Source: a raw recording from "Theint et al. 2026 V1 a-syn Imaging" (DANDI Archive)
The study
Lewy body dementias involve alpha-synuclein aggregates in cortical neurons and impaired visual perception. The authors inject alpha-synuclein pre-formed fibrils, which seed such aggregates, or a control solution into primary visual cortex (V1) of Thy1-jRGECO1a mice, then image them awake through a cranial window over the following months.

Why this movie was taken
It is one of many recordings, spontaneous or visually evoked, made to compare neuronal activity; it was not chosen for its content and may be uneventful. Mouse 649, head-fixed, upper layers of V1, 6 months after injection; the file does not say which injection. jRGECO1a brightens in neurons and their processes when they fire; it does not report aggregates. Left: fluorescence. Right: rise above baseline (dF/F against each pixel's 30th percentile, black 0% to white +64%); faint flickering grain is photon noise. By protocol, gratings in one of 8 directions were shown to the opposite eye for 1 s, with 3 s gray between; onset times and directions are unknown. Excerpt of 59.6 s, 150 frames, each averaging 4 raw frames taken at 10 Hz; 1.1 µm pixels. Frames are rigidly aligned; motion in depth remains.

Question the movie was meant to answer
Which structures in this field change in brightness during grating presentation, when, and do any changes repeat?

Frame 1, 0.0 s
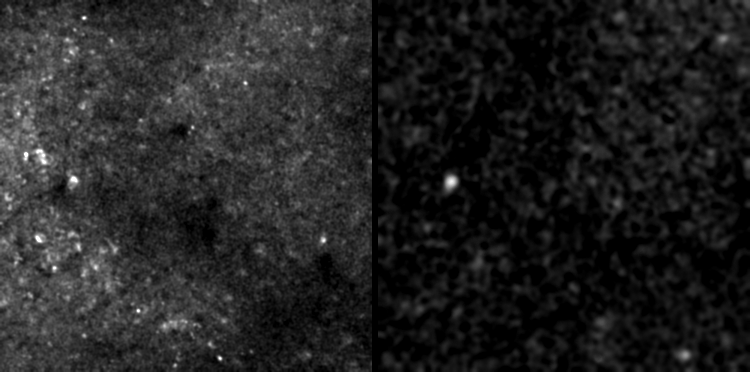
This is a patch of upper-layer mouse V1, where excitatory neurons receive visual input from thalamus and neighbouring cortex through a dense felt of dendrites and axons. When a neuron fires, voltage-gated channels admit calcium, which binds jRGECO1a and brightens it within tens of milliseconds. The signal then fades quickly as calcium is pumped out: in V1 of anesthetized Thy1-jRGECO1a mice it halves in about 110 to 180 ms (PMC6181368), so a cell can go nearly dark from one 0.4 s average to the next. In healthy V1, many neurons prefer particular grating directions, so a given cell should respond on some trials and stay silent on others. The study asks whether seeded alpha-synuclein alters such activity, though this animal's injection is unknown.

At this moment most of the tissue is near baseline: the neuropil shows only grain in dF/F, with no field-wide rise. One compact body, roughly 10 µm across and bright in raw fluorescence, stands well above its baseline, so it is probably a small soma that is active now. Fainter rises far from it may be other active structures. Few somata are resolved, so the plane is probably mostly neuropil. The dark gaps are probably blood vessels or their shadows. The bright specks could be lysosomes, where jRGECO1a is known to accumulate and stop responding to calcium (PMC4846379, PMC6181368), or lipofuscin. One frame cannot tie any of this to a grating.

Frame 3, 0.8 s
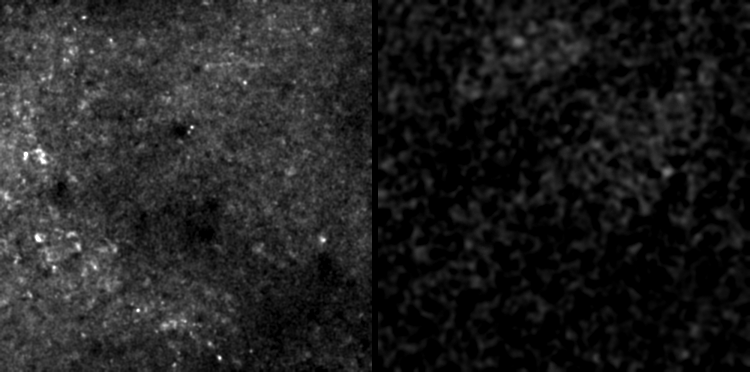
The small bright body beside the dark, probably vascular gap has stopped firing and is clearing its calcium. It falls to about a tenth of its rise by 0.4 s and is at baseline by 0.8 s. A drop that steep in one 0.4 s average is what jRGECO1a should give in these mice, whose signal halves in 110 to 180 ms under anesthesia, so spikes ending near 0 s explain it. Tissue shifting in depth is a poor explanation, because the gap and specks right beside it keep their shape and sharpness while the body dims. What remains at its place is a faint outline with a bright speck on its margin, as a resting soma with some stored indicator might look. The fainter spot far from it lasts through 0.4 s and is gone by 0.8 s, so the two did not fade together, as separately firing cells would not.

The neuropil shows only faint, broad patches at 0.8 s, barely above the grain. They could be weak population input, but they are too small to call a grating response.

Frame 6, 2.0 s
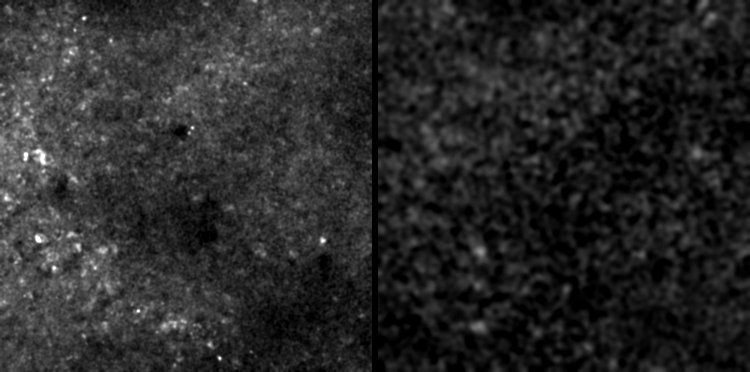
V1 neuropil begins to brighten as a whole: it is near baseline through 1.6 s, then at 2.0 s a weak, diffuse rise covers much of the field, strongest toward the speck-rich side. A simultaneous rise in so much felt suggests many dendrites and axons receiving input together, as at the start of a visual response. The neighbouring vascular gaps and specks keep their form, so a depth shift is unlikely to have produced it. One onset cannot yet be assigned to a grating.

One small structure behaves like a firing neuron or dendrite. Beside the cluster of bright specks, a compact spot is faint at 1.2 s and stands out at 1.6 and 2.0 s. That fits a short run of spikes admitting calcium, though the rise is small. Other spots at 1.6 s, including one far across the field, have faded by 2.0 s while new ones appear elsewhere, so these sites do not fire together. The neuropil patches of 0.8 s are gone at 1.2 s, before the wider rise begins.

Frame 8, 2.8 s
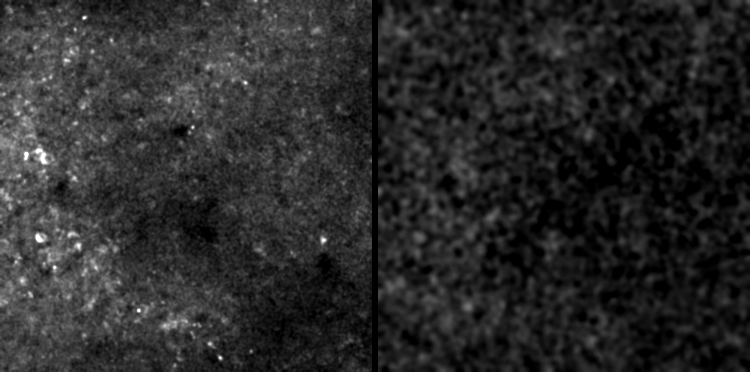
The V1 neuropil holds its rise and passes its peak: it is highest at 2.4 s and still raised at 2.8 s, mainly on the speck-rich side, while the opposite side changes less. With its onset between 1.6 and 2.0 s, the rise has already lasted about as long as a 1 s grating. Shared synaptic input to many dendrites and axons is the best reading, because the vascular gaps and specks keep their places and shapes throughout, so the imaged plane has hardly moved. In other mice, V1 neuropil responds strongly to moving gratings, and more reliably than the neurons beside it (PMC5519560). A single episode still cannot be assigned to a stimulus without a repeat.

The small active structure beside the speck cluster is close to baseline by 2.4 s, as expected if its burst has ended. A different compact site, a few tens of micrometres away, stands out at 2.4 s and is gone by 2.8 s. It is probably another dendrite or small soma firing briefly, since one 0.4 s average is long enough for the indicator to clear.

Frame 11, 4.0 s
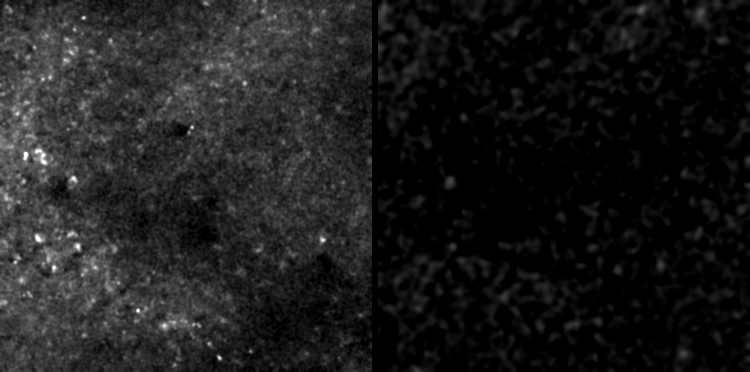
The shared V1 neuropil signal now switches off: it halves between 2.8 and 3.2 s and is at its lowest so far by 4.0 s. The whole episode therefore lasted a little over 1 s, rising before 2.0 s and ending after 2.8 s, which matches a 1 s grating followed by quick clearance of calcium. The vascular gaps and specks stay as they were, so the fall is not a loss of focus. At 4.0 s a central band lies darkest while the edges keep a weak signal, for which nothing here shows the cause.

A small structure in the speck row at the far end of the field from the earlier active spots gives a clear transient: it is near baseline at 2.8 s, jumps at 3.2 s, is weaker at 3.6 s and is gone by 4.0 s. A fast rise and slower fall suit a burst of spikes in a dendrite or bouton. It fires as the neuropil is already falling, so it is not simply following the shared input. A fainter spot just beyond it flashes only at 3.2 s, and the two may share a neurite. The body beside the vascular gap is faintly active again at 4.0 s.

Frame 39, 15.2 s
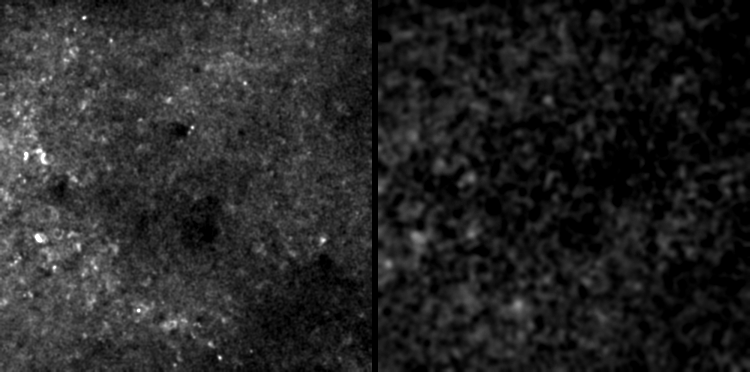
V1 neuropil repeats its field-wide rise on a regular beat, which is the first good evidence for a grating response. After the episode near 2.4 s it rises at 6.0 to 6.8 s, 10.0 to 10.8 s and 14.0 to 14.8 s, falling back each time. That is one rise per nominal 4 s trial, each lasting about 1 s. Its size varies, with raw fluorescence up about 4, 15 and 12% in the three trials, as differing directions or arousal could cause. Several bodies join in on the speck-poor side: one fires at 10.4 to 10.8 s and again at 14.0 s, another at 14.0 to 14.4 s. The specks and vascular gaps hold still, so activity rather than depth motion drives the rise. After the strong 10.4 s response the neuropil dips and a dark zone spreads around the central shadow, perhaps from a change in blood volume.

The body beside the vascular gap keeps another schedule. It flares at 7.2, 9.2 to 10.0 and 13.6 to 14.0 s, inside and outside these rises, as a spontaneously active cell might. A body at the field's edge fires at 5.2 to 5.6 s with a thin process attached, and again at 9.2 s. Others act singly, at 8.4 s and at 11.2 to 12.0 s.

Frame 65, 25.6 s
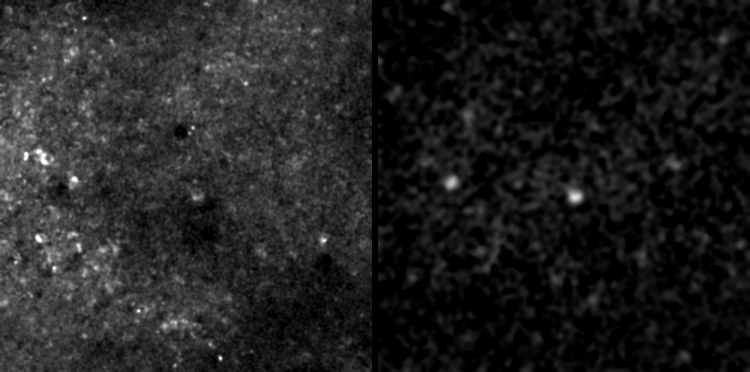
V1 neuropil gives two more responses on the 4 s beat, both small: 18.0 to 18.8 s and around 22.0 s, with raw fluorescence up about 3 to 4%. Their timing continues the series from 2.4 s, so they are probably weak responses to gratings, perhaps of directions that drive this patch little. An oblique neuropil band at 24.0 to 25.2 s falls between these responses. It is not visual by timing, and the specks and gaps do not move with it, so its cause is open.

The most neuron-like event is the body at the field's edge: silent at 21.2 s, it lights at 21.6 s together with a thin process attached to it, then weakens by 22.0 s and is almost gone by 22.4 s. This suits calcium entering a firing soma and its dendrite, and it is the same body that fired near 5.6 and 9.2 s. It starts just before the 22 s rise.

Other cells act on their own timing. A body in the speck cluster fires only at 22.0 s. The body beside the vascular gap is active at 15.6 to 16.0 s, 20.0 to 20.8 s and 22.0 to 22.4 s, then 24.4 to 24.8 s and 25.6 s. One near the central shadow rises at 24.8 s, peaks at 25.2 s and declines by 25.6 s, probably after a brief spike burst.

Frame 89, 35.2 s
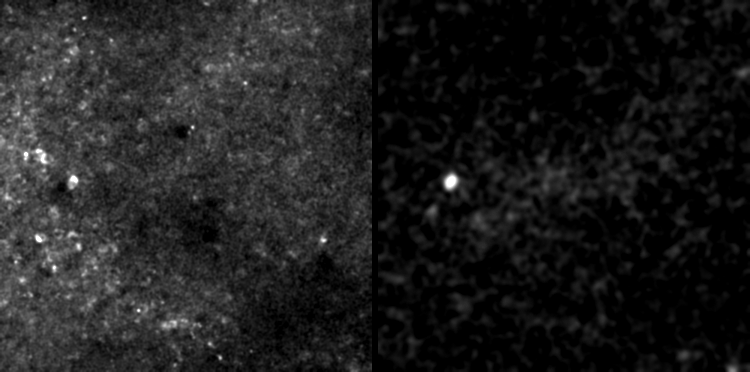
V1 neuropil answers three more trials on the same 4 s beat, at 26.0 to 26.4 s, 30.0 to 30.8 s and 34.0 to 34.4 s. Each is about 1 s of field-wide brightening, and the steady period makes grating-driven input the best explanation. The 26 s response ends abruptly. Bodies on the speck-poor side fire with it: one that answered at 10.4 and 14.0 s returns at 26.0 to 26.4 s but stays near baseline at 30 and 34 s. A cell driven by only some directions would do this.

The body beside the vascular gap is the strongest single signal but does not follow the trials. It flares at 28.4 to 28.8 s, is moderate from 33.6 to 34.4 s, silent at 34.8 s and very bright at 35.2 s. A dropout and return over 0.4 s averages is within what fast-decaying jRGECO1a allows, and the gap and specks around it look the same in all three averages. Separate spike bursts therefore fit better than movement through the plane. A neighbour a few tens of micrometres away stands out at 34.8 s, when the first is silent, probably by independent firing.

The body near the central shadow fires clearly at 28.4 to 28.8 s and faintly at 31.6 and 32.0 s, outside the neuropil rises.

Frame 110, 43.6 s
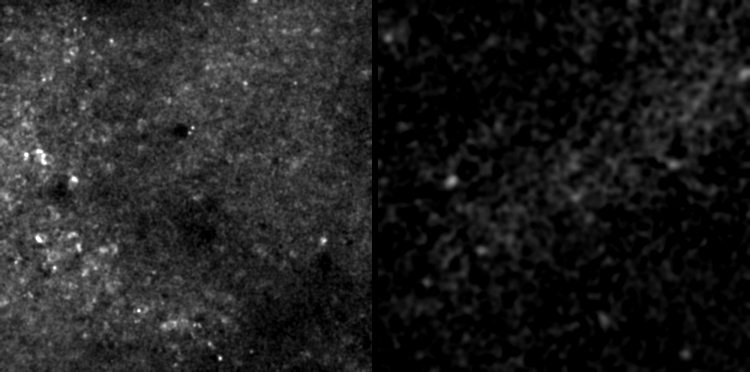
V1 neuropil keeps the beat: it rises from 38.0 to 38.8 s and again from 42.0 s, when a weaker response reaches its highest point at 43.2 s. The second is the least tidy of the series, since it outlasts 1 s and ends as an oblique band at 43.6 s, as if non-visual activity were added to the grating response. A compact body on the speck-poor side fires with both rises, at 38.0 to 38.8 s and 42.4 to 42.8 s. Between them the neuropil sinks to a low at 40.8 to 41.6 s and the central shadow looks broader. The specks and gaps do not shift, so this is probably lower shared input or more blood in the vessels, not lost focus.

The body beside the vascular gap fires in separate bursts: fading from 35.6 s, active at 37.6 to 38.4 s, very bright at 39.6 s, silent by 40.4 s, back at 42.0 to 42.4 s, silent at 42.8 s and moderate at 43.2 to 43.6 s. Some fall within the neuropil rises and some outside. Each decline suits calcium clearance after spikes in a small soma. A body in the speck cluster flashes alone at 41.2 s during the low, which again suits independent firing.

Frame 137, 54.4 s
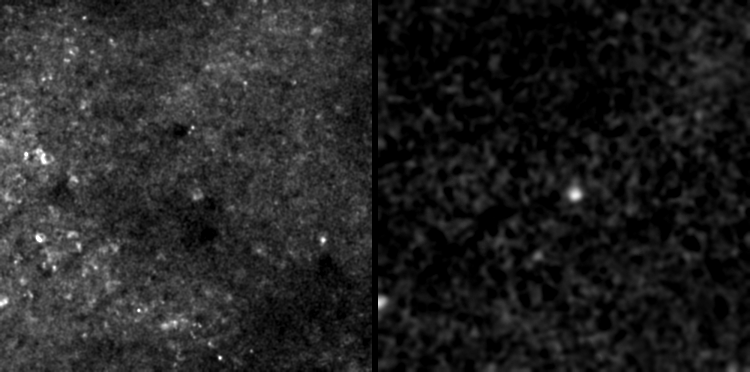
V1 neuropil gives two strong responses and one weak one, at 46.0 to 46.4 s, 50.0 to 50.8 s and 54.0 s, again one per 4 s and each about 1 s or less. Bodies on the speck-poor side fire with the 46 s response, including the one that answered at 10.4, 14.0 and 26.0 s, while it adds little at 50 and 54 s. Selective cells within a reliable shared response is what gratings of changing direction should produce. After 50.8 s the neuropil drops very low as the shadow broadens, while the specks and gaps stay in place.

Other cells fire between these responses. A roughly triangular body, probably a pyramidal soma or branching dendrite, lights at 48.0 to 48.4 s and more strongly at 52.0 to 52.8 s, peaking at 52.4 s, with two small spots nearby on the second occasion, perhaps related neurites. The speck-cluster body of 22.0 s fires again at 45.2 s, and the vascular-gap body at 48.8 s, before falling quiet from 50.4 s.

The body near the central shadow is very bright at 50.4 s, gone by 50.8 s, and returns from 54.0 s. Both flares fall in the neuropil rises, but those at 25.2, 28.4 and 32.0 s did not, so it is not consistently grating-locked.

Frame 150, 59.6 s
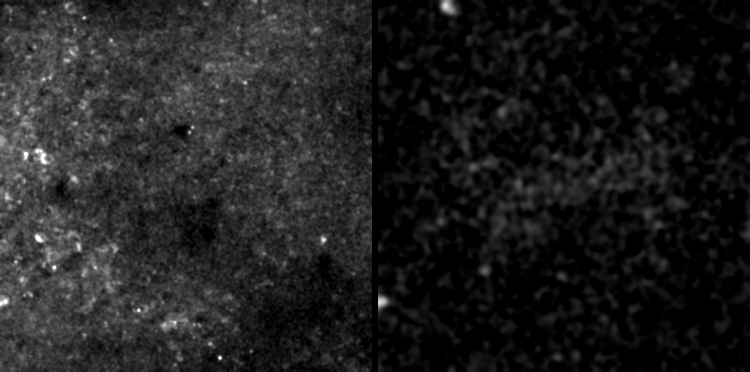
V1 neuropil completes the series with a response at 58.0 to 58.8 s that has gone by 59.2 s. One rise has now come in every 4 s trial since 2.0 s, fifteen in a row, starting about 1.6 to 2.0 s into each cycle and lasting about 1 s. Shared visual input explains a beat this regular, and depth motion does not, since the specks and gaps keep their pattern throughout. An oblique band is present from 57.2 s, before the response, and remains faintly at 59.6 s, so that component is separate and unexplained.

The body beside the vascular gap fires in three bursts: moderate at 54.8 to 55.2 s, stronger at 56.8 s and brightest at 58.8 s, and silent at 56.0, 58.0 and 59.6 s. Flares every 1.6 to 2 s are too frequent for one response per trial, so this cell probably fires largely on its own rhythm. A body at the field's edge is active from 54.0 to 54.8 s and again at 59.6 s. Both are bright at 54.8 s, so the two do not simply take turns in the plane. At 58.8 s a second body in the speck cluster, also seen at 6.4 to 6.8 s, flares too. The body near the central shadow fades after 54.8 s.

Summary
In upper-layer V1, spiking admits calcium into excitatory neurons and jRGECO1a brightens, while neuropil pools the signals of many fine dendrites and axons. The neuropil here brightens across the field every 4.0 s, in all fifteen trials of the clip (about 2.4, 6.8, 10.4, 14.0, and so on to 58.8 s). Each rise begins 1.6 to 2.0 s into the cycle, lasts about 1 s, and lifts raw fluorescence by 3 to 15%. Compact bodies fire in brief transients on top of this: some with the rises, many not. The most active is a body about 10 to 13 µm across beside a vascular gap, probably a small soma. It flares at 0, 7.2, 9.2 to 10, 13.6, 22, 28.4, 35.2, 39.6, 42.0, 48.8, 56.8 and 58.8 s, with weaker episodes between. Specks and gaps keep their pattern throughout, so depth motion is minor. Abrupt losses fit the indicator, which halves in 110 to 180 ms in anesthetized Thy1-jRGECO1a mice (PMC6181368).

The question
The movie answers most of this. The neuropil changes in every trial, at the protocol's own period, so the gratings very probably come on just before each rise, although their times are not in the file. Two spontaneous recordings of the same mouse show no such 4 s beat, though they come from earlier months. The rise scales with resting fluorescence, so light leaking from the screen does not explain it. Several compact bodies repeat with it. One on the speck-poor side is strongly active only in these windows (strongest at 10.4, 14.0, 26.0 and 46.0 s), and another joins 11 of 15 trials, with few flares outside them. Responding on only some trials would suit direction preference, but directions are unknown. The vascular-gap body is active equally often inside and outside the windows, and the body near the central shadow is not reliably locked either, so their activity is probably mostly spontaneous. Nothing here shows which injection this mouse received.

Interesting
1. Neuropil follows every trial while single bodies are selective or indifferent. In other mice, neuropil is likewise more reliable than neighbouring cells (PMC5519560). Trial-to-trial size varies about fivefold, through direction, arousal or both. I am confident of the locking, not of what sets its size. Stimulus records with pupil and running would separate these.

2. The vascular-gap body flares far more often than any other site noted, without regard to the gratings. It could be an unusually active neuron, tuned to something not shown. Whether seeded alpha-synuclein makes such cells commoner cannot be judged from one mouse; comparing spontaneous event rates between injections, with aggregates labelled, would test it.

3. An oblique neuropil band appears between responses, near 24 to 25 and 57 to 58 s, and the tissue around the central shadow darkens after strong responses, near 11, 27 and 51 s. The first could be internally driven activity, the second more blood in widening vessels. Confidence is low. A calcium-insensitive reference signal and vessel imaging would test both.

